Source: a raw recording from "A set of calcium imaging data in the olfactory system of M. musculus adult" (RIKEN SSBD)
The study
In vivo two-photon GCaMP imaging of the adult mouse olfactory system (sensory neurons, their axon terminals in glomeruli, mitral/tufted cells), made to compare activity during nasal airflow and during odors at several dilutions.

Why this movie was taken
It is one odor trial of many, not chosen for what it shows. A living, tracheotomized mouse has GCaMP3 (brighter when calcium rises) in mitral/tufted cells; that these are dendrites in glomeruli is inferred. Odor: cineol, 1:100 (from the file name). Artificial sniffing, one cycle per 0.6 s, is inferred. Odor onset near 55 s is inferred from other trials of the series, not recorded; offset is unknown. Both panels show the same 509 x 509 µm field. Left: fluorescence, lightly smoothed. Right: dF/F against the mean of 48-53 s; black no change, red +30%, yellow +80%, white +150% or more, blue -25%, cyan -50%. 88 frames, 0.429 s apart, 39.9-77.3 s of an 81 s recording. Limits: 3-frame running mean, too slow to resolve sniffs (flicker may be aliasing), detector offset not subtracted, no motion or bleaching correction, so tissue shifts can mimic signal changes.

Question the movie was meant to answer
Does fluorescence change around the time of the odor, and if so where, when and in which direction?

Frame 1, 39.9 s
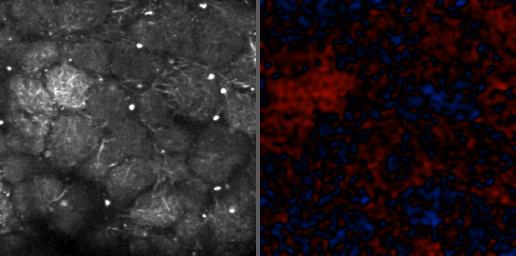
The olfactory bulb's glomerular layer is seen here at rest, with its calcium level already differing from one glomerulus to the next. Each rounded unit, packed against its neighbours with darker borders, is probably one glomerulus filled with the GCaMP3-labelled apical dendrites of mitral and tufted cells; fine branching processes are visible inside several of them. In the mouse, sensory neurons expressing the same odorant receptor converge on the same few glomeruli and release glutamate onto these tufts, while periglomerular and short-axon cells, unlabelled here, restrain both the input and the output. An odor is therefore encoded as a pattern of excited and suppressed glomeruli. The trial asks which of them cineol changes, on top of any drive from airflow itself, since airflow alone drives sensory axons in about half of all glomeruli in other rodent work (reviewed in PMC13116878).

Odor is not expected for about 15 s. The brightest cluster of glomeruli already sits roughly 10–15% above its own 48–53 s level, whereas two or three areas elsewhere are slightly below theirs; the rest is fine-grained noise. This suggests ongoing activity, perhaps airflow-driven, that fluctuates by region, although slow drift or bleaching could contribute. Raw brightness alone cannot rank activity, because it also reflects GCaMP3 expression. The compact, very bright spots do not change and are probably not signalling dendrites.

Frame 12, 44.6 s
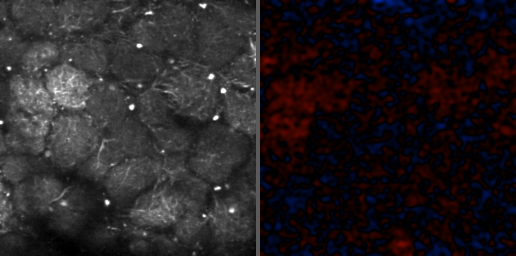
The glomeruli are still in their pre-odor state, and the brightest cluster is waxing and waning together rather than holding a steady elevated level. Its dendritic calcium signal falls from about 12% to 4% above reference within a second, then partly recovers and fades twice before ending about 5–8% raised. These reversals make drift or bleaching a poor explanation for them, though a slow decline runs underneath.

The rises recur roughly every 1.5 s. A 0.6 s sniff cycle sampled every 0.43 s would alias to that period, and in two repeat trials of the same field the cluster's main glomerulus pulses at it too before odor, whereas the glomerulus just beneath the cluster does not. The cluster is therefore probably following airflow, through mechanosensitive sensory input to its mitral/tufted tufts; the running mean should shrink such a rhythm about fivefold, so the true swing is larger. Elsewhere, a fibre-rich glomerulus across the field shifts from slightly below to slightly above reference, and a small glomerulus cut by the field's edge flickers. Similar changes after odor onset should not automatically be attributed to cineol.

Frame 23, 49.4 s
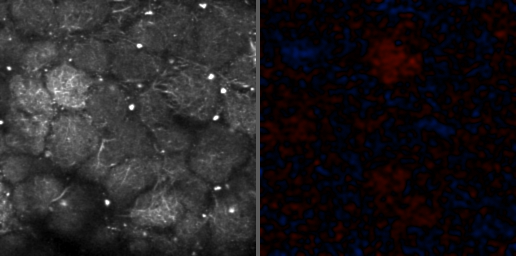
Before any expected odor, individual glomeruli are briefly active one at a time. A dim glomerulus near the field's edge, with fibres radiating through it, rises about 7–10% by 47.6 s and fades within the next one to two seconds. Another, between the bright cluster and the fibre-rich glomerulus, goes from about 6% below reference at 48.5 s to about 7% above it at 49.4 s. Both signals fill the glomerular outline and largely spare the neighbours, which favours local calcium entry over tissue movement.

Mitral and tufted cells sharing a glomerulus are known to fire together through gap junctions and dendritic glutamate release, often paced by external tufted cell bursts; a spontaneous shared burst is therefore a plausible cause. Sensory or airflow input remains possible. The second glomerulus's dip need not be inhibition, since its own rise inflates the 48-53 s reference.

The bright cluster meanwhile settles toward reference, with weak rises near 45.9 and 47.6 s that keep roughly the earlier 1.5 s spacing, as expected if airflow still paces it.

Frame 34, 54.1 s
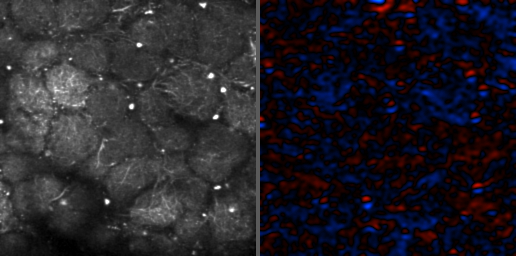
Single glomeruli keep taking brief turns of activity before the expected odor. The burst seen at 49.4 s fades as the neighbouring fibre-rich glomerulus rises at about 50.2 s. A glomerulus in the far corner then goes from below reference to above it by 51.1 s, and a small one beside the bright cluster rises near 53.2 s and is gone by 54.1 s. This turnover fits independent excitation of each glomerulus's mitral/tufted tufts better than one shared drive, though the sequence need not mean activity is passing between them.

From about 52.4 s the tissue has shifted slightly: the inert bright spots all show a gain on one side and a loss on the opposite side, growing by 53.2 s and persisting. Fine edges now give false changes. The fibre-rich glomerulus had already fallen below reference at 51.9 s, probably partly because its own burst raised that reference, so inhibition is not established. Weak broad rises at 54.1 s are not yet evidence of cineol.

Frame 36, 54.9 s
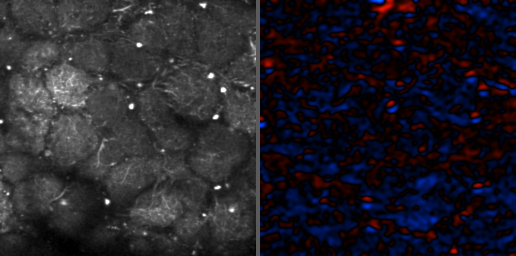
At about the expected odor onset, the glomeruli show no clear cineol response. The weak broad rises present at 54.1 s shrink over the next 0.8 s instead of growing, so they were probably background fluctuation and not the first odor-driven calcium. The running mean borrows from neighbouring frames, so a strong response starting just after this point should already be showing faintly; none is.

The one regional trend is downward. A second bright glomerulus with coarse dendrites, well away from the original fibre-rich one, spreads from patchy to fairly uniform dimming below reference, as does the tissue beside it. Its mitral/tufted tufts may be falling quiet between bursts, or periglomerular inhibition may be reducing their input, but the tissue shift persists and could lower the signal by moving these dendrites out of focus. The original fibre-rich glomerulus remains slightly below reference, with less dimming than before. A fibre at the field's edge gains signal beside a matching loss, which favours movement over calcium entry.

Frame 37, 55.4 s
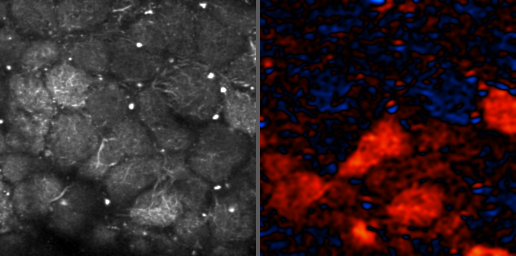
Cineol has probably just reached the sensory neurons: at least half a dozen separated glomeruli now rise together, unlike the earlier one-at-a-time bursts. Their mitral/tufted tufts gain roughly 20–40% within one frame, including a central pair with a thick dendrite, the coarse-dendrite glomerulus, one at the edge beside the fibre-rich glomerulus, and a small dim one. Since the running mean dilutes a sudden rise, the true jump may be larger and slightly later. The signals fill glomerular outlines while the inert spots keep the same paired gain and loss, so this is calcium, not movement.

The probable cause is glutamate from sensory axons whose receptors bind cineol, amplified by external tufted cells. All the risers lie in one part of the field, with a sharp boundary at one scan line and nothing rising beyond it. That is what odor arriving partway through a scan would produce, so the glomeruli still silent need not be less sensitive.

The bright cluster and the fibre-rich glomerulus lie in the silent part and stay about 4% below reference, so neither yet shows an odor effect. The coarse-dendrite glomerulus's rebound shows its dimming was not lasting suppression.

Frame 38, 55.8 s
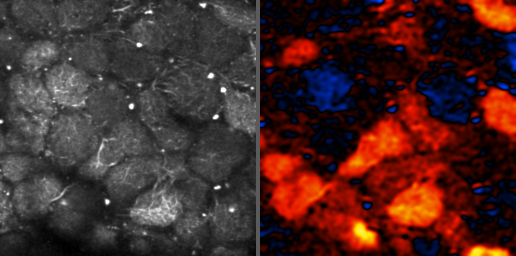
The probable cineol response is strengthening across the field. The first glomeruli to rise climb together: the coarse-dendrite glomerulus goes from about 22% to 47% above reference, and the small dim one reaches about 70–80%, partly because its baseline is low. A thick dendrite at the edge of another responder gains signal too. These even steps are what one abrupt rise spread over three frames by the running mean would give.

Glomeruli in the rest of the field now join, including a corner one that goes from near reference to about 45%, a small one near the bright cluster, and weaker ones beside the fibre-rich glomerulus. Their delay is about one scan and they all lie in the part scanned first; in two repeat trials they rise with the others. It therefore reflects when each area was scanned, rather than weaker receptor binding.

At the same moment the main glomerulus of the bright cluster dims to about 10% below reference, and a glomerulus cut off by the field's edge near the edge responder dims by about 13%. The inert spots barely change, which favours reduced mitral/tufted calcium, through interglomerular inhibition or loss of ongoing sensory drive. The fibre-rich glomerulus does not dim further.

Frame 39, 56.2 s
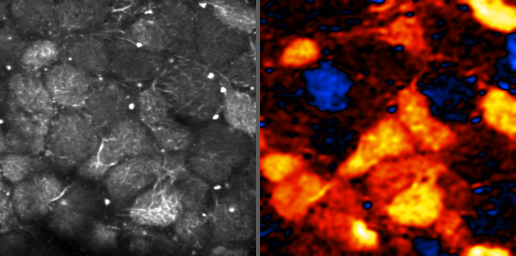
The cineol response is still building, and it stays confined to particular glomeruli. The coarse-dendrite glomerulus climbs to about 75%, while the small dim one and the corner one reach about 100%. The weak responders beside the fibre-rich glomerulus roughly double to about 46%, closing the gap on the central pair as expected if their delay was only one scan. A single jump would take about three frames to emerge from the running mean, so the first responders may already be near plateau.

Calcium also rises in the thick processes joining the coarse-dendrite glomerulus. If these are apical dendrites, their mitral/tufted cells are probably spiking, since action potentials are known to invade these dendrites and open calcium channels.

The bright cluster's main glomerulus dims further, to roughly 16% below reference, and the edge-cut glomerulus to about 20%, while another small one at the edge beyond the coarse-dendrite glomerulus begins to dim. Suppression growing with excitation in other mitral/tufted glomeruli has been attributed to interglomerular inhibition (PMC11908152), but suppression has also been found to accompany a drop in glutamate input (PMC8059884), so withdrawn sensory drive is an equal candidate. The fibre-rich glomerulus instead becomes patchier and no dimmer, so suppression there is weakly supported.

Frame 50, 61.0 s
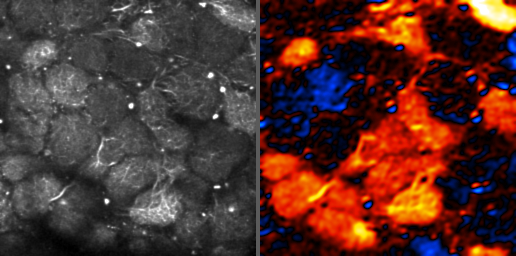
The cineol response has peaked and each glomerulus is now declining on its own course. Most responders crest near 57 s. The glomerulus with the thick central dendrite weakens by 58 s, its neighbours beside the fibre-rich glomerulus hold longer, and the edge responder falls from about 85% to 37%. The corner glomerulus stays above 100%, while a dim one beside the small dim responder keeps gaining until about 58–59 s. A small glomerulus touching the coarse-dendrite one rises to about 40–45% by 58 s and loses most of that by 61 s. Such different courses argue against bleaching. Receptor adaptation and presynaptic inhibition of sensory terminals probably contribute. GCaMP3 usually decays within about a second, so the lasting signals imply continued calcium entry.

The bright cluster's main glomerulus stays roughly 13–19% below reference, with weaker dimming in its neighbour by 61 s. The edge-cut glomerulus reaches about 27% below and the one beyond the coarse-dendrite glomerulus about 17–22%. The edge-cut one dims as deeply in two repeat trials, so its suppression is odor-linked; the main one dims less there, so the tissue shift, which grows to about 2.5 µm, may deepen it here. The fibre-rich glomerulus rises about 10% near 59 s, then eases, so it is weakly excited rather than suppressed.

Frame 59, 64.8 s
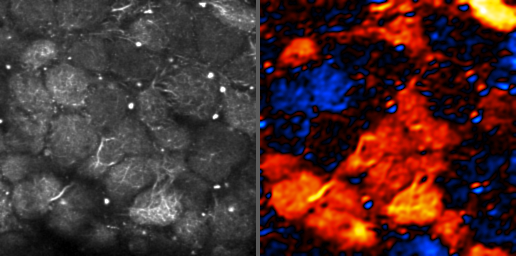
The cineol response is separating into lasting and fading glomeruli. The edge responder beside the fibre-rich glomerulus loses more than half its remaining signal, from about 37% to 12%, and the one with fibres trailing from it drops from about 55% to 32%, mostly after 63 s. The coarse-dendrite glomerulus holds at about 52–57% and the corner one eases only from about 117% to 98%, so their mitral/tufted tufts are probably still being driven. Stronger receptor binding or slower adaptation could sustain them; a lingering, falling odor concentration would affect all of them and fits the differences less well.

The small glomerulus touching the coarse-dendrite one becomes active a second time: having nearly lost its first odor response, it rises again from about 62.3 s, reaches roughly 45% near 64.0–64.4 s, then weakens. Its neighbour's steadiness argues against spilled light. A second rise also appears in one of two repeat trials. It is therefore a reactivation, perhaps a burst of the tufts' own while the odor is present, and not late recruitment.

Dimming in the bright cluster's main glomerulus persists near 15–18%, as does that of the two glomeruli cut by the field's edges, and the cluster's neighbour dims more uniformly, though its trend is much weaker in the repeat trials and may partly be tissue shift.

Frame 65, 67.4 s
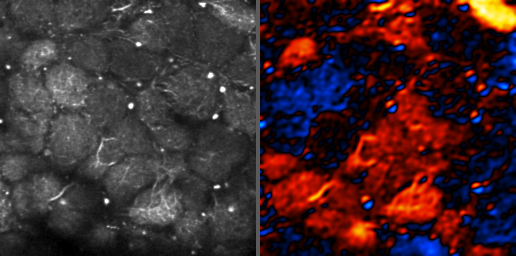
The cineol response is now weakening in most glomeruli that had held on, and in the last frame many lose drive abruptly. The coarse-dendrite glomerulus slides from about 52% to 31–34% above reference, a large part of it at the end. The edge responder beside the fibre-rich glomerulus is back near reference by about 67 s. Between 67.0 and 67.4 s, three adjoining glomeruli around the thick edge dendrite fall together, from roughly 27–36% to 15–24%, and a responder at the field's far edge drops by a third. Inert spots keep their paired gain and loss, so movement is unlikely, and the running mean may hide a sharper drop.

Neighbouring glomeruli usually receive different receptor inputs, so a joint fall suggests a shared cause. The loss is greatest in the area scanned last and barely begun in the area scanned first, including the corner glomerulus, still near 90%. That gradient is what a field-wide fall in cineol, probably odor offset, would give if it came partway through a scan; local periglomerular inhibition is not needed to explain it. The thick dendrite and the small dim responder, at the group's margin, stay elevated at about 40–50%.

Dimming in the bright cluster's main glomerulus changes by no more than its usual fluctuation.

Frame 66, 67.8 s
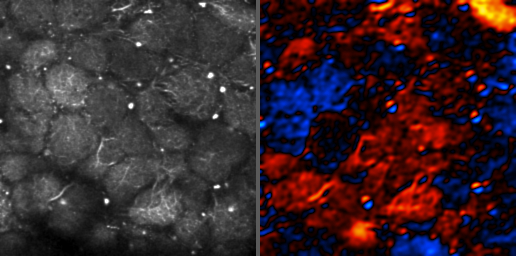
The loss of drive now reaches nearly all the responding glomeruli at once. The coarse-dendrite glomerulus drops from about 31–34% to 20–22% above reference, the central glomeruli with the thick dendrite weaken, and both that dendrite and the one at the edge lose signal. The corner glomerulus loses about a third of its response, from 88% to 59%, though it remains above the rest. The inert spots barely change, and an unresponsive glomerulus among them stays near reference, so neither movement nor bleaching explains this well. A fall this widely shared fits declining cineol, probably odor offset, and the same fall occurs within about one frame of this time in two repeat trials. A trough in sniff-driven input would not repeat so precisely.

As the excitation falls, a previously unresponsive small glomerulus beside the bright cluster gains about 5%. In the cluster, the main glomerulus stays about 13% below reference while one of its neighbours dims from about 6% to 11%. Inhibition or lost airflow drive could hold them down; neither is distinguished here.

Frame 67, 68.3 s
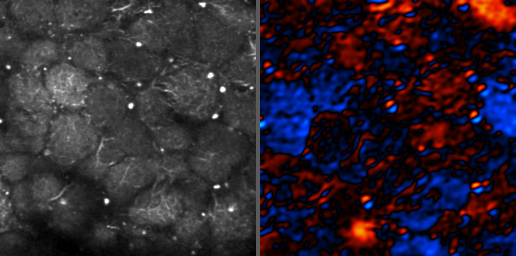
The cineol-driven excitation collapses across most of the remaining responders within about one frame. The coarse-dendrite glomerulus drops from roughly 20% above reference to slightly below it, and signal falls in its joining dendrites too; the central and edge-dendrite groups return close to reference. The inert spots keep the same paired gain and loss, so this is calcium leaving the tufts. The speed and reach fit loss of odor drive, probably offset.

The corner glomerulus eases to about 35–40%, trailing most others by about one scan because it lies where scanning begins. The small dim responder behaves differently: it holds near 37–45% as a compact focus, so its calcium clears slowly or its cells keep firing. The edge responder beside the fibre-rich glomerulus now dims uniformly, to about 20% below reference, which could reflect lingering inhibition or adapted sensory input.

Two glomeruli move the other way as odor drive ends. The small one beside the bright cluster, silent during odor, reaches about 13% above reference, as it does in two repeat trials, so this is probably an offset response, through rebound or disinhibition. The edge-cut glomerulus suppressed since onset recovers to about 7% below. The bright cluster's main glomerulus becomes only slightly less dim while its neighbours stay low.

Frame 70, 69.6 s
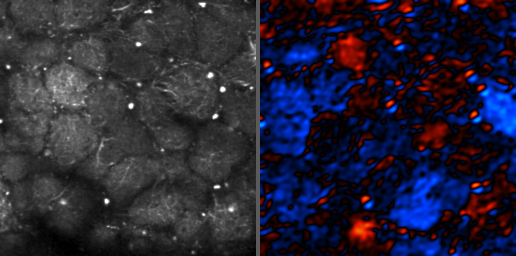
The glomeruli pass from odor-driven excitation into a quiet phase, with several falling below their pre-odor level. The corner glomerulus drops from about 35–40% above reference to near it in 1.3 s, an ordinary decay, close to that of the other glomeruli scanned early. The coarse-dendrite glomerulus continues down to roughly 18–20% below reference, mostly by 69.1 s, then levels off. The edge-dendrite group also dips slightly, and the edge responder beside the fibre-rich glomerulus dims to about 26% below.

Lingering inhibition, adapted sensory terminals or afterhyperpolarization could quiet these tufts. The same two glomeruli fall about as far in two repeat trials, so chance bursts in the reference or a focus shift are unlikely explanations.

Activity is not lost everywhere. Near the bright cluster, the small glomerulus that turned on as the odor response collapsed climbs to about 20% above reference, while its neighbour, itself a former responder, falls about 15% below. The timing is shared by both repeat trials, which makes this an offset response rather than a spontaneous burst; rebound firing or release from inhibition are possible causes. The edge-cut glomerulus returns to reference from its odor-long suppression. The compact focus in the small dim responder fades slowly, to about 32–34%.

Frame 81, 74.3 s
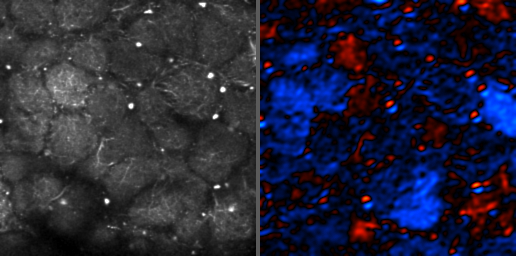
The glomeruli have settled into a slow post-odor state, with calcium above reference in some and below it in others. The edge responder stays about 25% below reference and the coarse-dendrite glomerulus about 20%, though the latter's dim area shrinks slightly. Seconds of depression fit lingering inhibition, adapted sensory input or lost airflow drive better than the brief after-effect of a burst; its recurrence in two repeat trials argues against a focus shift.

The offset-responding small glomerulus near the bright cluster holds about 20% until 72.6 s, then eases to about 14%. Its tufts are therefore probably under sustained drive, perhaps disinhibition, rather than in a short burst. The compact focus in the small dim responder declines from about 32% to 17%, and a small glomerulus below the fibre-rich one, also a former responder, from about 14% to 7%, so both look like slow tails of the odor response.

Weak activity also returns: a glomerulus beneath the offset-responding one crests at about 9% near 72.6 s, and one at the field's corner rises by 74.3 s. The bright cluster's main glomerulus, briefly only 7–8% below reference, dims again to about 13%.

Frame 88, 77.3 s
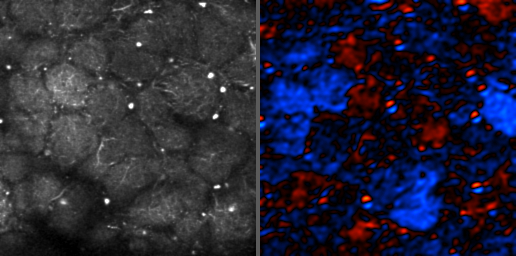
The glomeruli return to small, separate fluctuations after the odor, while the depressed responders stay depressed. The small glomerulus below the fibre-rich one fades until about 76 s, then rebounds to roughly 14% above reference by 77.3 s. One in the edge-dendrite group reaches about 9%, and a corner glomerulus fades and returns. Their timing differs, resembling the one-at-a-time bursts before odor more than renewed cineol drive. The offset-responding glomerulus near the bright cluster continues its slow decline, from about 14% to 11%, as the one beneath it strengthens slightly, though that need not be a handover. The compact focus keeps declining.

The edge responder and coarse-dendrite glomerulus remain about 24% and 19% below reference, nine seconds after excitation collapsed. Their 1.5 s ripple, probably airflow-driven, has also shrunk to less than half its pre-odor size, and does so in two repeat trials. Lost or adapted sensory drive from airflow is therefore a likely part of their low state, although lingering inhibition of the terminals would look similar. The bright cluster's main glomerulus dims again after a slight easing near 76.4 s. It was already drifting down before odor, so odor-locked inhibition alone does not explain its level; slow bleaching or a lasting focus shift may contribute.

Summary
Mitral and tufted cells send apical dendrites into glomeruli, where sensory axons excite them and local interneurons restrain them. Before odor (39.9–54.9 s), single glomeruli rose 5–10% and faded in turn, while about ten scattered glomeruli, including the bright cluster, pulsed weakly every 1.5 s, probably an aliased airflow rhythm. At 55.4–55.8 s separated glomeruli rose together, probably because cineol reached their sensory neurons; the one-frame lag between parts of the field is scan timing. Thick dendrites gained calcium too, and most responders crested near 57 s, some above 100%. The bright cluster's main glomerulus fell about 16%, and two glomeruli cut by the field's edges about 20–27%. Responders declined at different rates: the edge one was near reference by 67 s, the corner one still near 90%. Excitation then collapsed field-wide at 67.4–68.7 s, probably at odor offset. Some responders undershot until 77.3 s, the small dim one decayed slowly, and a glomerulus silent during odor turned on.

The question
Yes: fluorescence changes, mainly upward, in a particular set of glomeruli. Excitation begins at 55.4 s, is strong by 56.2 s, declines unevenly, and largely collapses by 68.3 s. It fills glomerular outlines and joining dendrites while inert spots barely change, and the same glomeruli respond at the same times in two repeat trials, so movement, bleaching or chance do not explain it. Decreases are answered in part. The glomerulus at the field's edge near the edge responder dims by about 25–30% with onset and recovers at offset in all three trials. The bright cluster's main glomerulus dims at onset in all three, but more deeply and lastingly here, where the tissue shifts by up to 2.8 µm. Attribution to cineol, as opposed to a flow change when the odor is switched, still rests on inferred timing without a blank.

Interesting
1. The edge responder and coarse-dendrite glomerulus went from excited to about 25% and 20% below reference for nine seconds. Both carried the 1.5 s rhythm before odor, and it shrank afterward, in all three trials. Lost airflow-driven input after adaptation could explain this; elsewhere, habituation after prolonged odor was traced to the sensory neurons (PMC4585128). The low signal is fairly certain, its cause is not. Stopping airflow, imaging sensory terminals and GABA receptor blockers would test it.

2. A small glomerulus near the bright cluster, silent during odor, rose to about 20% as excitation collapsed and decayed over nine seconds, in all three trials. The offset timing is clear; rebound, disinhibition or a flow change at odor switching are guesses. Varying odor duration and blank trials would separate them.

3. During odor the edge responder lost nearly all its signal within ten seconds while the corner one lost about a third, in all three trials with some variation. Receptor affinity, adaptation or presynaptic inhibition could set this. The difference is clear, the mechanism a guess. Varying dilution and recording odor concentration, with imaging of sensory terminals, would separate input from local processing.

